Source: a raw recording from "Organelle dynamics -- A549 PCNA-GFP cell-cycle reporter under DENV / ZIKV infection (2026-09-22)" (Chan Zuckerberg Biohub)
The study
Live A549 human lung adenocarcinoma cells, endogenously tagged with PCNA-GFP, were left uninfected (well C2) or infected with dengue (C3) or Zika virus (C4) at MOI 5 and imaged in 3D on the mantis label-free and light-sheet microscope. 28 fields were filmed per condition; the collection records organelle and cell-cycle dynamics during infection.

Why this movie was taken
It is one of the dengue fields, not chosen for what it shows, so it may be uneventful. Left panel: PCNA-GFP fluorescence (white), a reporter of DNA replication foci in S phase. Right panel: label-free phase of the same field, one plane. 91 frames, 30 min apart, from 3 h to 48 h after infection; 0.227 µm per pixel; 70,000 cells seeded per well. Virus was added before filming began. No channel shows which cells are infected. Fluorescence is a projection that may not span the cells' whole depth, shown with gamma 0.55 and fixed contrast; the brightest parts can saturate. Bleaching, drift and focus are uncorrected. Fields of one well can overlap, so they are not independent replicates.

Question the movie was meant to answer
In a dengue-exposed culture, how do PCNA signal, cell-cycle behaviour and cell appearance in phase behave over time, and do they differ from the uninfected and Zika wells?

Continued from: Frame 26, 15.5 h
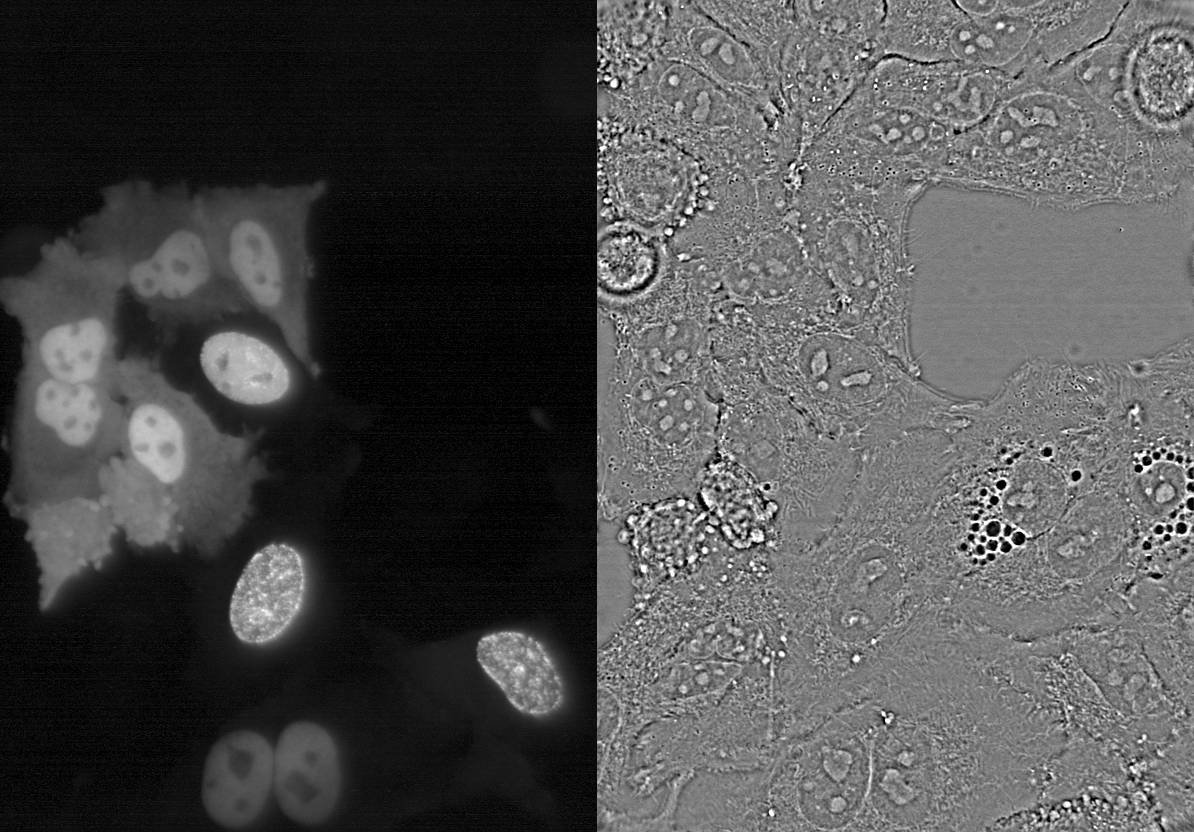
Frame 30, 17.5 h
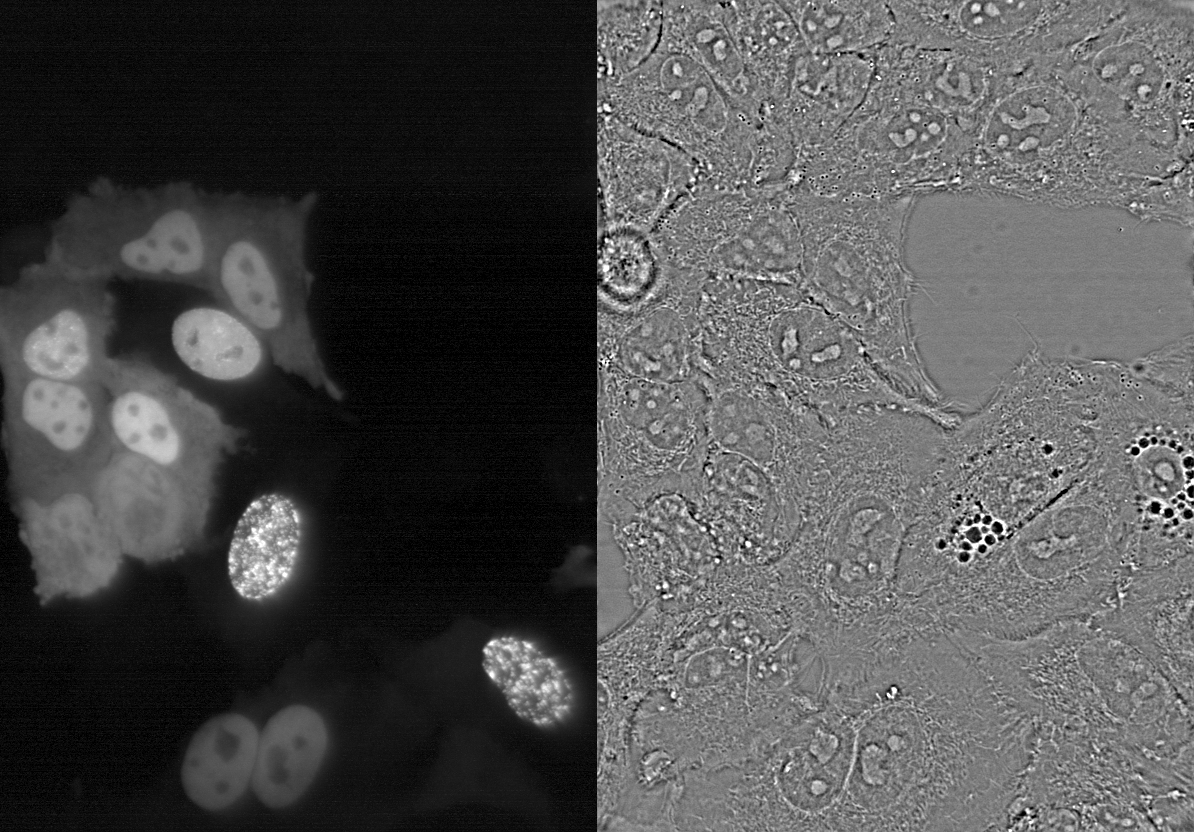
One daughter of an earlier division now begins replicating its own DNA: the upper nucleus of the left-hand pair stays smooth through 17 h, then gains PCNA foci by 17.5 h, about 10–11 h after mitosis. Its neighbour, probably its sister, remains smooth, so the two do not fire origins in step. A complete G1 and re-entry into S in this dengue-exposed field argue against a general G1 block, although infection of this cell is unknown.

The corner and central nuclei develop coarser, brighter foci, suggesting progression beyond mid S. The oval nucleus regains none: apart from weak specks at its rim and beside a nucleolus, its PCNA stays as even as at 15.5 h, so the loss of foci was lasting. It has not divided 2 h later, whereas earlier cells entered mitosis 1 to 1.5 h after losing theirs; this would fit an unfinished S phase or a longer G2. The newest daughters flatten and show nucleoli in phase, while PCNA remains largely cytoplasmic.

The upper-right round cell elongates and flattens by 16.5 h, consistent with mitosis. The blebbing upper-left cell smooths, weakening the death reading; its neighbour has stayed round about 7 h.

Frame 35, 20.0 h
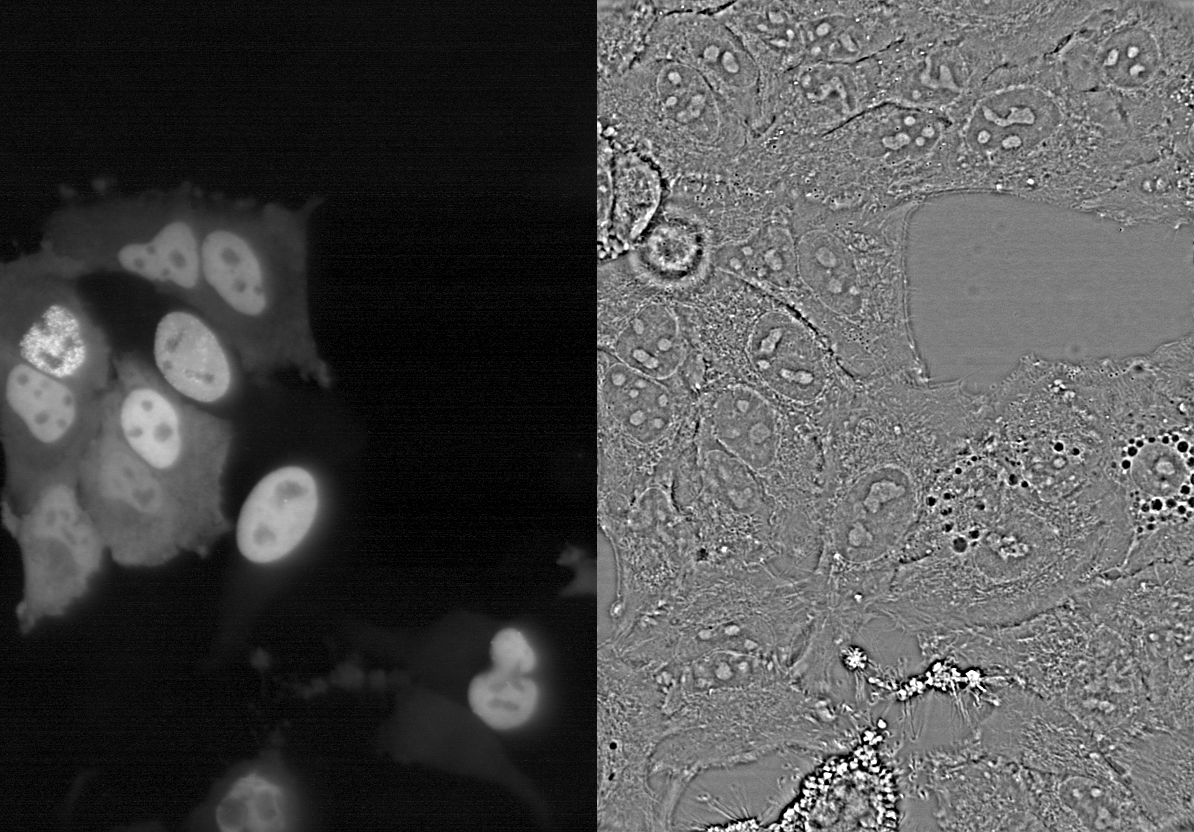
The corner and central nuclei complete DNA replication, each through the same late-S sequence. The corner nucleus is down to sparse, large foci at 18.5 h and nearly smooth by 19 h. The central nucleus follows, with scattered foci at 19.5 h and smooth PCNA with dark nucleoli at 20 h. S phase lasted roughly 14 h and 13 h, counted from their first clear foci at 5 and 7 h: the first two complete S phases in this film. The corner nucleus then pinches into two lobes, but PCNA stays nuclear, so this is interphase deformation rather than division. The replicating G1 daughter strengthens its foci; its neighbour and the oval nucleus remain smooth.

The dim pair, never seen in S phase, collapses abruptly between 18.5 and 19 h into a granular, blebbing mass trailing retraction fibres. Both nuclei contract together, suggesting one binucleate cell. Death is likely but unconfirmed, and dengue cannot be assigned as its cause.

Meanwhile, the droplet-filled cell rounds by 18.5 h and respreads by 19 h with its droplets dispersed, probably between two daughters. The formerly blebbing upper-left cell rounds with a central band resembling a metaphase plate at 19 h, further against death.

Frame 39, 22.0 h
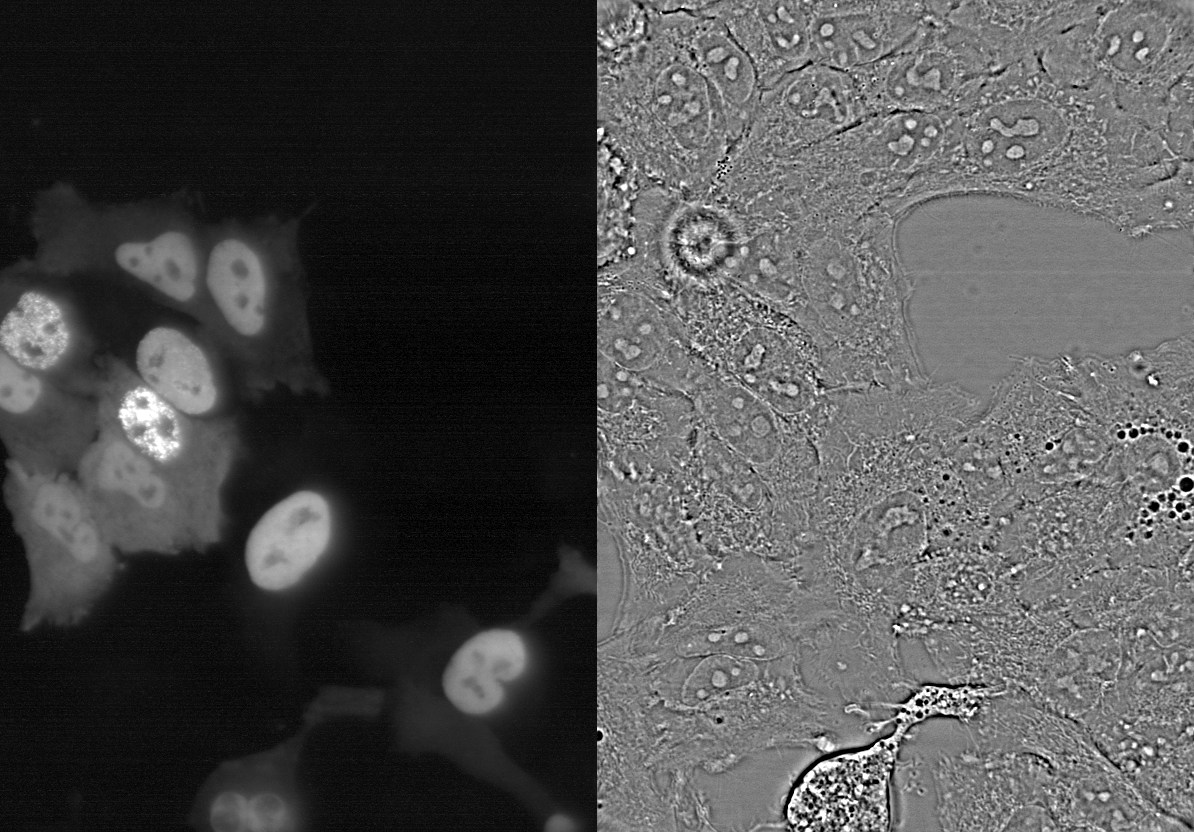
A long-waiting cell enters S phase: the bright nucleus, probably the one wedged among the first replicating cells, is smooth through 21 h, then fills with dense PCNA foci by 21.5 h as many origins fire. If the tracking is right, its G1 exceeded 18 h, showing a prolonged pause rather than permanent arrest. The left-hand daughter keeps replicating; its probable sister remains smooth.

G2 is now longer in two cells. The corner nucleus, smooth since 19 h, rounds from two lobes into an indented oval, and the central nucleus, smooth since 20 h, remains intact. Neither divides within the earlier 1–1.5 h. This could be normal variation, DNA damage or viral stress.

The collapsed dim cell loses its blebs, regains a smooth outline and retains PCNA around two nuclear profiles, weakening my likely-death reading. Beside the droplet-filled cells, another contracts on retraction fibres at 21 h and respreads by 21.5 h, possibly after division. The persistently round cell has now lasted about 11 h.

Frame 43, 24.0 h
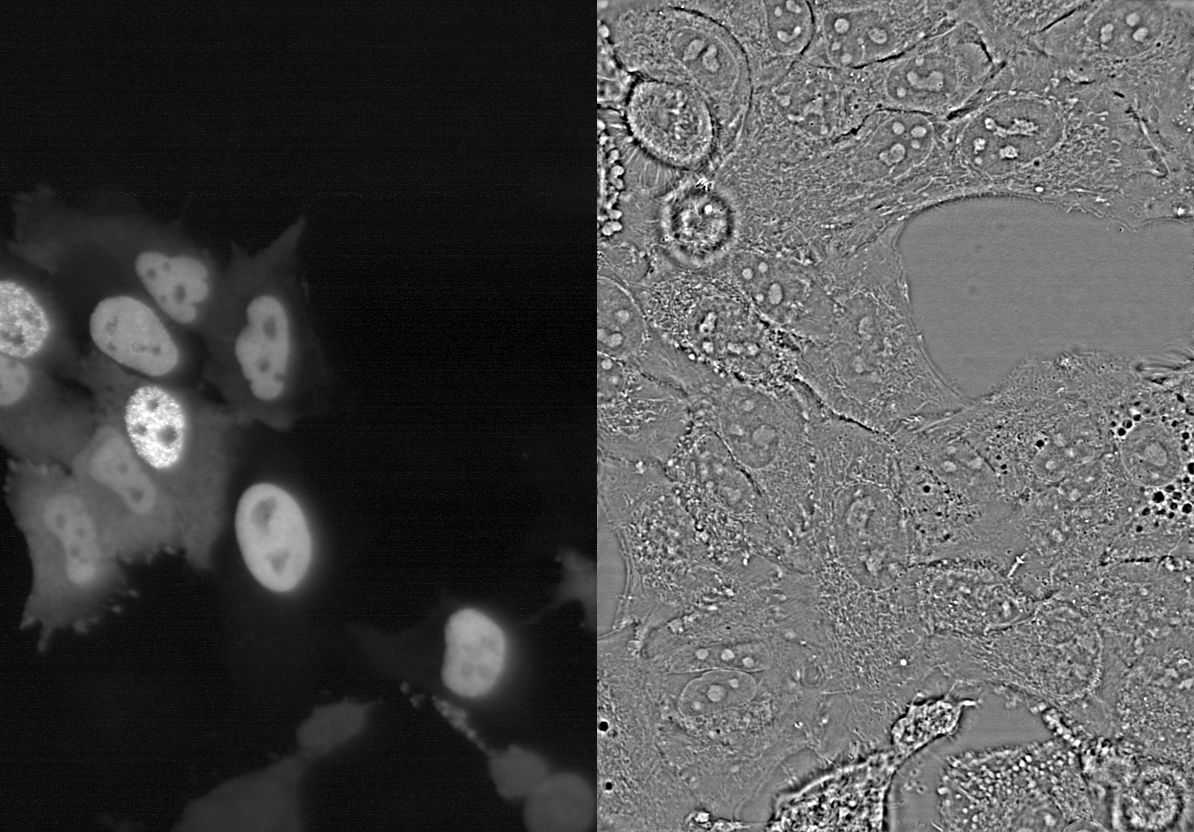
Two cells are now holding in a much longer G2 than the first dividers, with no visible mitosis. The central nucleus has stayed intact and smooth for about 4 h since its replication foci disappeared, and the corner nucleus for about 5 h. The corner nucleus loses its deep indentation and its nucleoli become less distinct by 24 h, perhaps early prophase or just a change of orientation. Dengue RNA replication is usually well established by now, but two cells cannot separate viral stress from DNA damage or normal variation.

S phase itself proceeds: the late-starting bright nucleus and the left-hand daughter keep dense foci. The upper smooth nuclei, probably older daughters, become more lobed but show no S entry.

Mitotic entry has not stopped everywhere. In phase, an upper-left nucleus turns mottled by 23 h and its cell rounds by 24 h, probably into mitosis. At the lower right, a weakly expressing cell withdraws and rounds, leaving a beaded trail by 24 h; division, detachment and death all remain possible.

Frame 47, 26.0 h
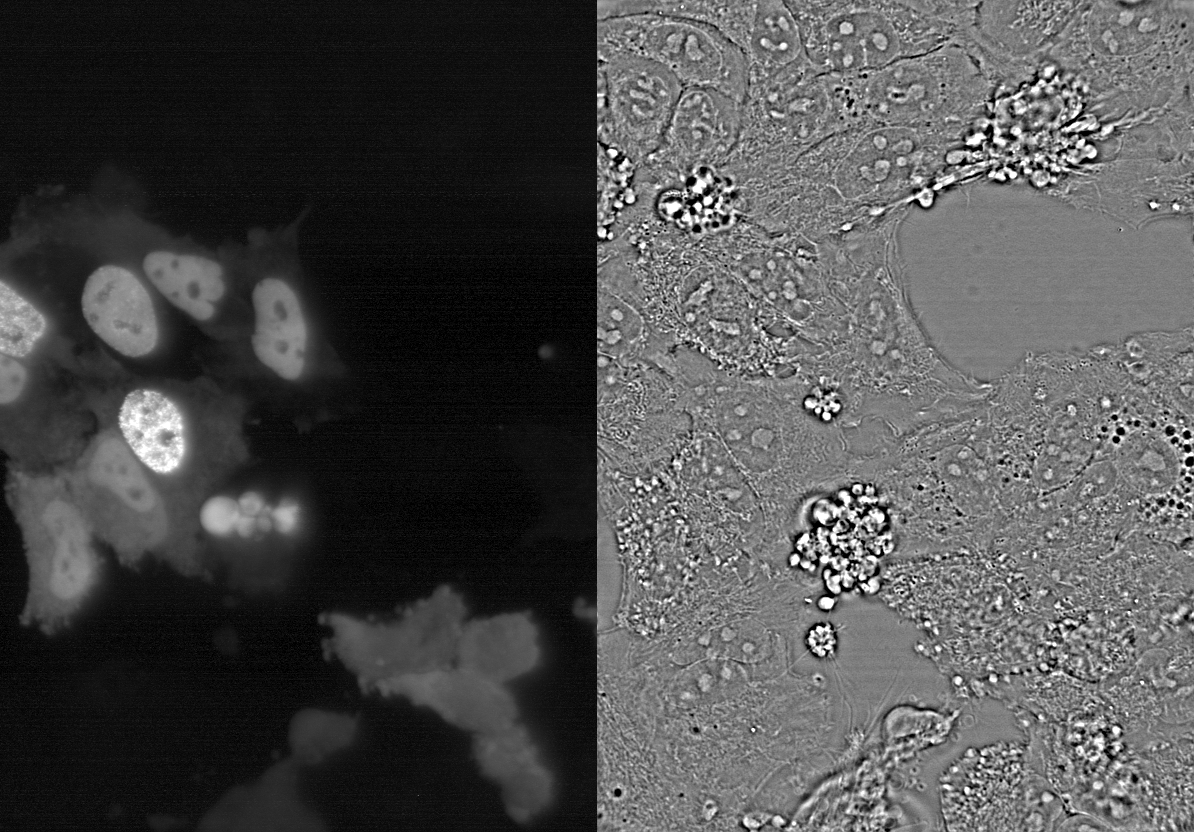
A cell held in prolonged G2 now dies instead of dividing. The central nucleus is intact and smooth through 25 h. By 25.5 h it shrinks inside a violently blebbing cell, and by 26 h PCNA lies in several compact globules, indicating nuclear fragmentation and strongly suggesting apoptosis, about 5.5 h after S phase ended. The corner cell takes the other route after a similar G2 of about 5.5 h. PCNA escapes its nucleus by 24.5 h, a dark chromosome band crosses the rounded cell at 25 h, and two daughters are respreading at 25.5–26 h. Delayed G2 therefore does not dictate one fate. Two uninfected fields of this experiment include G2 phases of up to about 4.5 h, so the delay is only somewhat longer than in controls.

Below them, a weakly labelled cell, round since at least 23 h, becomes two bodies at 25.5 h, probably after a slow mitosis. In phase, the upper-left mitotic cell yields two daughters by 25 h. The long-rounded cell beside it breaks into blebs by 25.5 h, and a flat cell bordering the upper gap does so between 25.5 and 26 h, so both are probably dying. This clustering fits dengue-induced death, but infection is unmarked. Both replicating nuclei retain foci.

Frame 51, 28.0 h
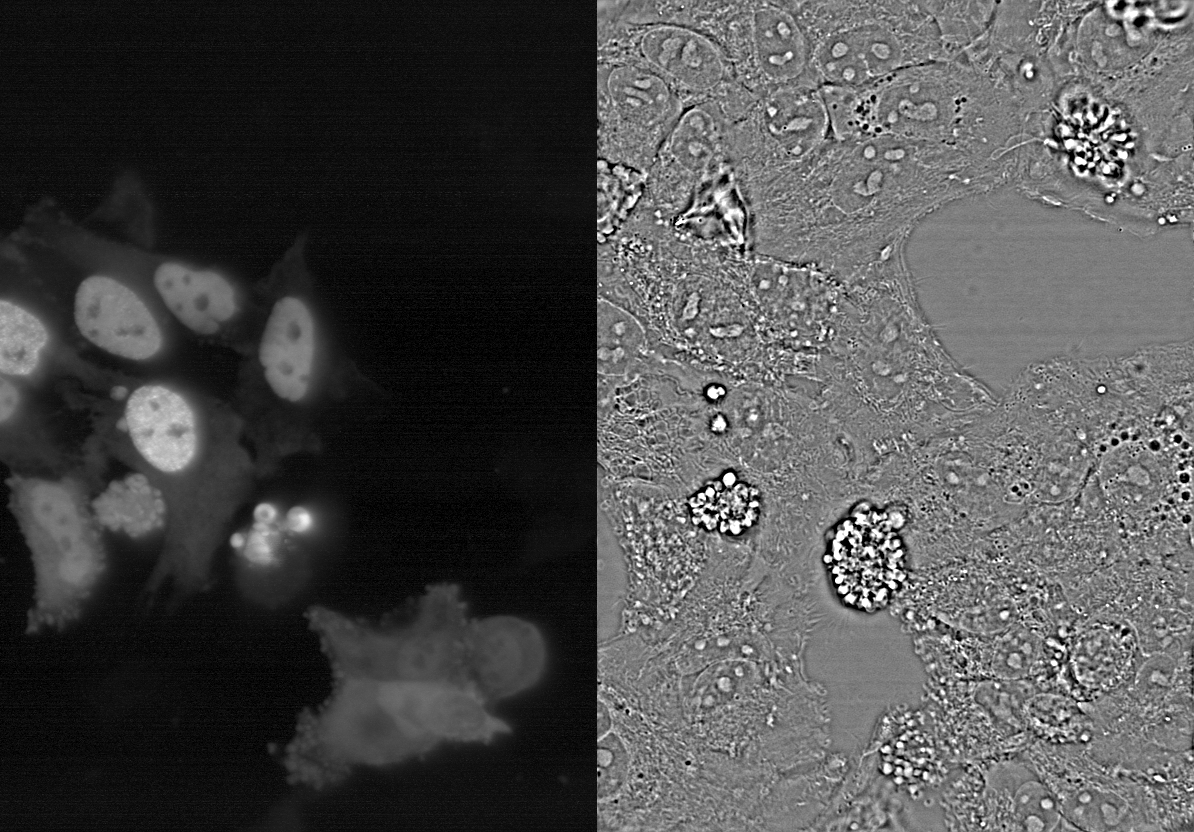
A second labelled cell collapses beside the first death, this time without any recent S phase. The cell tucked under the replicating nucleus, probably a daughter of the 15 h division still in G1, is flat with clear nucleoli at 26 h. By 26.5 h it is a blebbing ball, and two small PCNA-containing bodies lie apart from it by 27.5 h. PCNA stays spread through the ball rather than in bright globules, so apoptosis is likely but less certain, since other blebbing cells here have recovered. The neighbour dead after G2 breaks into separate, partly hollow PCNA-filled bodies, supporting apoptosis.

The bright nucleus above loses its replication foci. They are strong at 26 h, weaken at 26.5 h and give way to a fine grain by 27 h, only about 5 h after its origins fired. Two S phases in this field took 13–14 h, and no coarse late-S pattern appeared, so replication has probably stopped unfinished.

The corner cell's daughters keep spreading. In a weakly labelled cell just below them, one nucleus is darker than its cytoplasm at 26.5 h, consistent with a recent division and PCNA not yet reimported.

In phase, the cell above the gap withdraws its processes and compacts by 26.5 h. The upper-left blebbing cell becomes angular, leaving its death unconfirmed. Dengue remains a plausible but untested cause.

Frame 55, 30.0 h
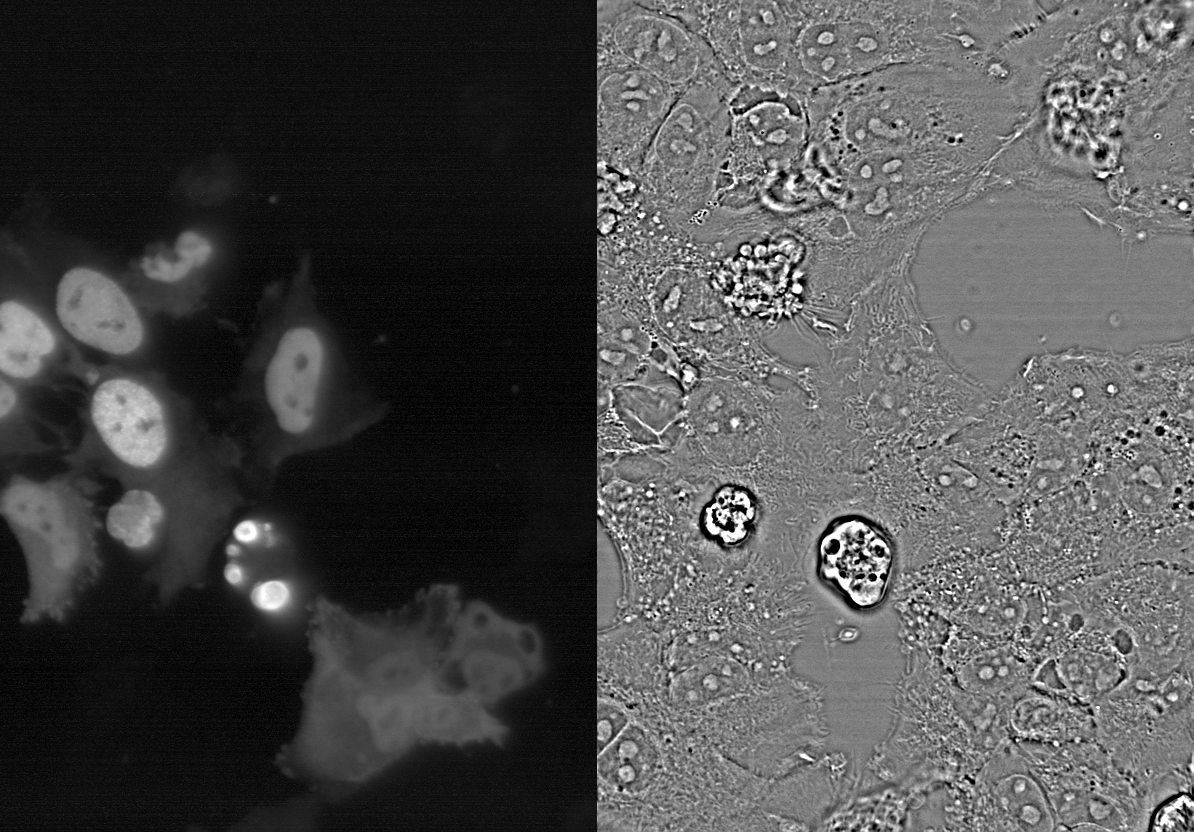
A third labelled cell now collapses, again without a preceding S phase in view. The upper smooth nucleus, probably an older daughter held in G1, keeps clear nucleoli through 29.5 h. By 30 h its PCNA lies in compact, irregular lobes within a blebbing cell still trailing retraction fibres, which favours apoptotic nuclear condensation, though one time point cannot confirm it.

The two earlier collapses have not recovered. The cell that died after G2 keeps PCNA in a few bright, hollow bodies while its many blebs merge into a smoother, rounded outline in phase. The G1 cell shrinks to fewer, larger lobes, strengthening the death reading.

Replication fades among the survivors. The left-edge daughter still has weak foci at 28 h and is smooth by 28.5 h, about 11 h after they appeared, again without coarse late-S foci, so it has either reached G2 or stopped early. The bright nucleus keeps only a fine, even grain, leaving no labelled nucleus in view with clear replication foci. One of the corner cell's daughters respreads with large PCNA-poor spaces, perhaps vacuoles. Clustered deaths across cell-cycle stages fit dengue cytotoxicity, but infection remains unmarked.

